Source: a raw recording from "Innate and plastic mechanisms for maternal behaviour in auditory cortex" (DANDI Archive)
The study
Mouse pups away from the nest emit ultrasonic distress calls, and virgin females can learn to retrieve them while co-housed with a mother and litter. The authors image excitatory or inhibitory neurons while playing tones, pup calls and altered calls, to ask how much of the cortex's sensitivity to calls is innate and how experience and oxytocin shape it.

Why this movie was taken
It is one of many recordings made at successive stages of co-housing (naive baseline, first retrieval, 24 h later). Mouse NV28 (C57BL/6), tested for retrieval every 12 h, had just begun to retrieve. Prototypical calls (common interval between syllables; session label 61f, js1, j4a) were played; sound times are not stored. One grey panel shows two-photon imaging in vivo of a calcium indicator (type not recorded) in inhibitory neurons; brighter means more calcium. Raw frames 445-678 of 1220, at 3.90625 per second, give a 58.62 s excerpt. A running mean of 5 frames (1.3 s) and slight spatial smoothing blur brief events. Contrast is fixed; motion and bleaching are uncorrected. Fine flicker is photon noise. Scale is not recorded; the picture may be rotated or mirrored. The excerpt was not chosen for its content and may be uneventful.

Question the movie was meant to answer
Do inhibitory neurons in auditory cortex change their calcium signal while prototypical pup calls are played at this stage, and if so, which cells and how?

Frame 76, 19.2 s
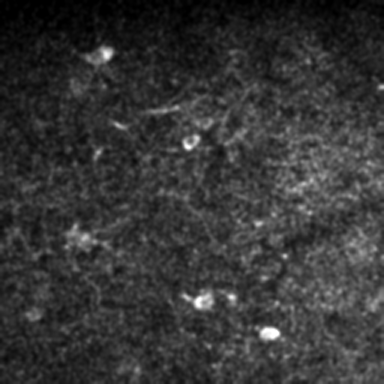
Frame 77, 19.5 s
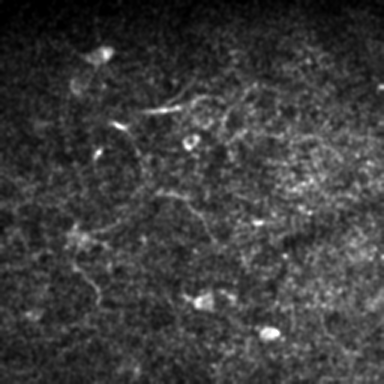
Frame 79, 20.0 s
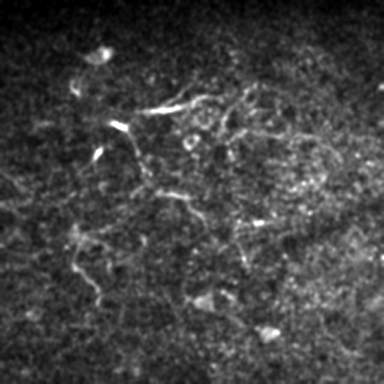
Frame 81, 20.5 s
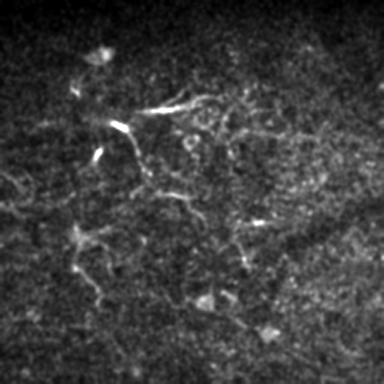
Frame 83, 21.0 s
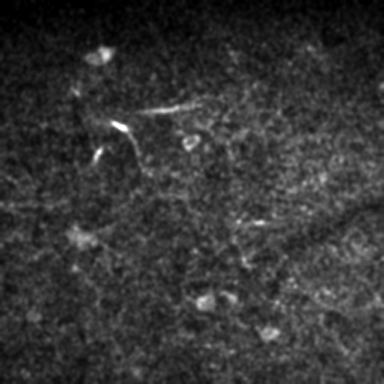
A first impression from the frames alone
Field-wide neurite calcium event that leaves the labelled somata behind. Seen: within under a second many separate dendrites, beaded processes and the neuropil brighten together. The segments reach nearly three times their quiet level. No labelled soma starts a rise; the lower somata dim, and the left multipolar body is overtaken by its own dendrites. Known: interneuron dendrites can carry local or synaptically driven calcium, and some interneuron classes inhibit others. Inference: the active arbour belongs to cells outside the plane, or calcium entered dendrites without matching somatic firing. Suppression of the lower somata by the active cells would also fit. A coincident depth shift is not excluded for the somatic dimming.

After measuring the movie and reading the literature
Inhibitory fibres flare together without visible cell bodies
In one mouse, thin branches of inhibitory brain cells lit up together for a second or so in three clear events, during which at most one of eight visible cell bodies brightened with them; the cause is untested.

The parent cells, trigger and mechanism could not be tested: there is no depth stack, second channel, cell-type marker, sound time or movement record. What follows is what is seen.

Inhibitory neurons in this field carry calcium indicator in somata, branches and fine neuropil. About 19 s into the clip many branches light up together. Six of six hand-picked process sites reach 2.0-2.8 times their preceding level, half-rising at frame 77 or 78. Among elongated objects picked blindly from quiet frames about half rise over 1.5-fold, so many but not all take part. The field dims at frame 84 and brightens again by frame 91: two pulses with a tail.

At frame 79 none of eight visible bodies rises over 30% above local background, and two fall over 10%. The lower-right cell was still rising at frame 76, then dropped. The lower somata's declines are no faster than elsewhere in the clip, so they need no inhibition.

Laser, display or sideways motion do not explain it: gain varies from 1.2 to 2.0 across the field and shifts stay within 0.3 px. Depth is less clean. A puncta change and a depth proxy show that the plane had shifted by frames 45-60. The proxy is 0.38 before and 0.40 during the event, so there is no step at onset, but drift may have coloured soma levels. The five-frame running mean and smoothing blur timing to about a second; they cannot create a rise in branches and not in somata, though they could hide order within a second. The clip is an excerpt, so event rates are unknown.

Two other recordings of this mouse share the field. One repeats the full pattern at frames 42 and 82, with one and none of eight somata rising; the other is partial at frame 71. Three recordings from two other mice show none, but few branches are visible there. Soma silence is not a rule: 14 of 20 neuropil peaks included at least one rising soma.

The plainest explanation is synchronous activation of interneurons mostly above or below the plane. True dendrite-only calcium is possible but unshown. Suppression of lower somata is weak: pooled p = 0.007 with background subtraction, 0.061 without; neuropil alone without subtraction shows nothing, p = 0.73. Flares also occur during pitch-shifted calls, so nothing ties them to prototypical calls or retrieval.

Neuropil bursts in a labelled interneuron class are known in striatum (PMC6338468), and branch-wide interneuron transients in hippocampus. What remains new is the setting, in one mouse. The record and abstract mention no such events; the full paper was unavailable.

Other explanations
1. Dendrite-autonomous or synaptic calcium without somatic firing, about 12%. For: dendrites rise while visible somata do not. Against: 0 bright branches could be linked to a visible silent soma, so no dissociation within a cell is shown. The multipolar body with the lower-left process is unproven.

2. Depth shift as the whole cause, about 8%. For: punct1 dips at frames 82-84, punct2 fell earlier, and the neighbour-plane share was already 0.38-0.52 in frames 45-74 against 0 (by construction) in frames 1-40. Against: share 0.38 before and 0.40 at the event, so no step; branches visible beforehand; ring and top somata hold brightness; shift at most 0.3 px; recurrence. The proxy is rough, since calcium changes also alter structure. Depth change may well have contributed to the earlier soma brightening near frame 50 and the later dimming.

3. Active cells suppressing the lower somata, about 10% as a contributor. For: dendrite against lower-soma group correlation -0.33, -0.55, -0.12 in three clips (pooled two-sided p = 0.007, local background subtracted). Against: unsubtracted -0.20, -0.48, 0.00 (p = 0.061); broad neuropil p = 0.73 unsubtracted, 0.05 subtracted, so subtraction makes part of it; only 1 of 3 single clips reached p < 0.05 for neuropil at zero lag; decay in the ordinary range; at frame 79 only 2 of 8 bodies fell over 10%. Post hoc, one mouse.

4. Laser, detector or display change: excluded in practice.

Percentages overlap because rival 3 can coexist with the best explanation.

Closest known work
Nearest: PMC6338468 (opened): striatal cholinergic interneuron GCaMP6s in freely moving mice. Same: field-wide synchronous bursts in the neuropil of a labelled interneuron class, distinct from visible somata after background subtraction. Differs: striatum, endoscope, slow decay, and somata follow the neuropil rise by about 2 s. Left as new: only the setting, resolved branches of inhibitory cells in auditory cortex, in one mouse.

PMC6428725 (opened): two-photon imaging of CA1 interneuron dendrites in awake mice. Same: branch-wide dendritic transients, dominant during locomotion. Differs: dendrites traced to somata, and large events synchronous with somatic ones.

PMC8360660 (opened): putative layer 1 neurogliaform cells co-activated in anaesthetised rat. Same: synchronous superficial interneurons. Differs: somata, evoked by hindlimb stimulation.

PMC11785373 (opened): supralinear dendritic calcium in interneurons in slices; supports the possibility in rival 1 only.

PMC6751373 (opened): describes VIP activation by movement in auditory cortex and VIP suppression of SST cells; possible drivers only, no neurite imaging.

PMC8387235 (opened): photometry and units in auditory cortex during co-housing; no such event in the passages read.

PMC11247929 (abstract only): neurogliaform activity correlates with locomotion in visual cortex.

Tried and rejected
In-plane motion: rejected, at most 0.3 px in the event. Uniform gain change: rejected. Faster-than-usual dimming: rejected. All-or-none ensemble: rejected, recruitment is graded. Every visible process joining: rejected, about half do. General exclusion of somata from neuropil peaks: rejected, 14 of 20 include one. Lagged neuropil to soma-group relation: zero-lag dip p = 0.021 in rec_15980826, 0.104 in main, 0.219 in rec_15980822; peaks at -6 to -8 s in two clips not consistent. Undoing the 5-frame average: dendrite reconstruction oscillated with period 5 and was not used. Ring-cell dip after subtraction: attributed to bright processes in its annulus, since raw is nearly flat.

